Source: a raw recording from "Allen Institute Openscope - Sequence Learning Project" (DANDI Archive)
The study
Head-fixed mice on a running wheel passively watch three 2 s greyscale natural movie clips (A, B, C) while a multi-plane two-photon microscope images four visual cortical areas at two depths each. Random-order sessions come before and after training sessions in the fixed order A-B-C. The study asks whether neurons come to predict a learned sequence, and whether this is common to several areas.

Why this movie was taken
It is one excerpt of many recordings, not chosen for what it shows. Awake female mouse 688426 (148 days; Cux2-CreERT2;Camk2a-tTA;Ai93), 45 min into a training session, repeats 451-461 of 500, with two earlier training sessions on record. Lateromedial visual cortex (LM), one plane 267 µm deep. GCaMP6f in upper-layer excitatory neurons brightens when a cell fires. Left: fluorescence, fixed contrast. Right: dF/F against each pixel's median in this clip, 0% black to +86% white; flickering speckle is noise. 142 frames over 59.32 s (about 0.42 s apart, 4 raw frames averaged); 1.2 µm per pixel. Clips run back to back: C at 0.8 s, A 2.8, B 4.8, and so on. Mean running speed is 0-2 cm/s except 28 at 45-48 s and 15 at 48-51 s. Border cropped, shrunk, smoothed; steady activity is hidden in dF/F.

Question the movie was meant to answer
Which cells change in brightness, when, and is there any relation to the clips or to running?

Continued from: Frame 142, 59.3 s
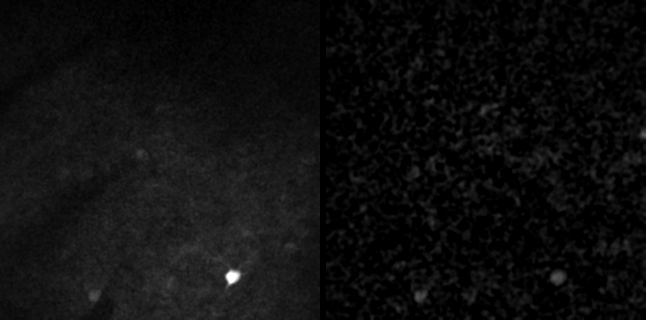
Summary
Excitatory neurons in LM combine visual, recurrent and feedback input. Their spikes let in calcium, which GCaMP6f reports and pumps then clear. Throughout this excerpt firing is sparse. Small groups fire at about 4.6 s, 7-8 s, 13-15 s, 16.8-17.7 s, 38.7-39.1 s and 45.4 s, with near-silent lulls between them. Membership changes, though some cells recur in different company.

Two neurons dominate. The brightest fires three bursts, peaking at 7.6, 41.7 and 52.6 s. Each time calcium rises through most of its visible arbor, probably by back-propagating spikes, and then fades from thin branches before the soma. Its soma halves in about 2 s after the first two bursts, but holds near its peak for about 3 s after the third and is still fading at 59.3 s.

The lower-left soma, which is also the cell seen at 0.0 s, has long episodes at about 20-25, 27-31 and 37-45 s, plus weaker rises at 10.1, 18.5 and 58.5 s. Each long episode is two or more abrupt bursts followed by clearance, and a chain of thin segments, probably its dendrites, lights with the main rises.

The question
The movie answers this partly. It shows clearly which cells change and when: the brightest neuron (7.2-8.4, 41.2-42.1, 51.3-59.3 s), the lower-left soma (0.0, 20.2, 21.9, 27.3, 28.2, 37.4, 41.2, 58.5 s), the left pair (7.6-8.4 s) and the row at 17.2 s.

I saw no dependable relation to the clips. The brightest neuron's bursts begin in C, B and A, and the lower-left soma's rises fall in all three clips at varied phases. About as many sites keep a repeatable phase as chance predicts. Responses in four or fewer of the ten cycles would often be missed. A group of about seven cells fires at 45.4 s, as running begins and 0.5 s into A, but groups as large form at rest and no lasting plane-wide rise follows. One bout cannot establish or exclude an effect. Fixed order alone cannot test prediction.

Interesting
1. The brightest neuron loads almost its whole visible arbor during rare bursts. This could reflect back-propagating spikes, with or without local dendritic spikes; in layer 5 cells of V1, distal dendrites needed high-frequency somatic firing or strong dendritic input (PMC6974354). I am fairly confident of real firing, but not of the mechanism. Each event starts within about 0.5 s of some clip change, counting a weak somatic rise at 51.3 s, but three events are too few to test. Fast volumetric imaging of soma and dendrites with patch recording would help.

2. That neuron's soma clears slowly, most of all after the third burst, and its center and rim become similar as it fades. Indicator buffering, some of it in the nucleus, could contribute, but the difference between bursts points also to a larger calcium load or longer firing. The cell may be unhealthy or abnormally excitable. I am confident of the slow clearance and unsure of its cause. Nuclear counterstaining, and decay times compared across expression levels, would help.

3. The lower-left soma bursts repeatedly for several seconds and then stays silent for whole cycles. This could be slowly varying excitability or recurrent drive more than one sustained discharge. I am confident of the separate bursts, but only guessing at the cause. Voltage imaging, pupil tracking, and comparison across all 500 repeats, random-order sessions and grey screen would separate these.

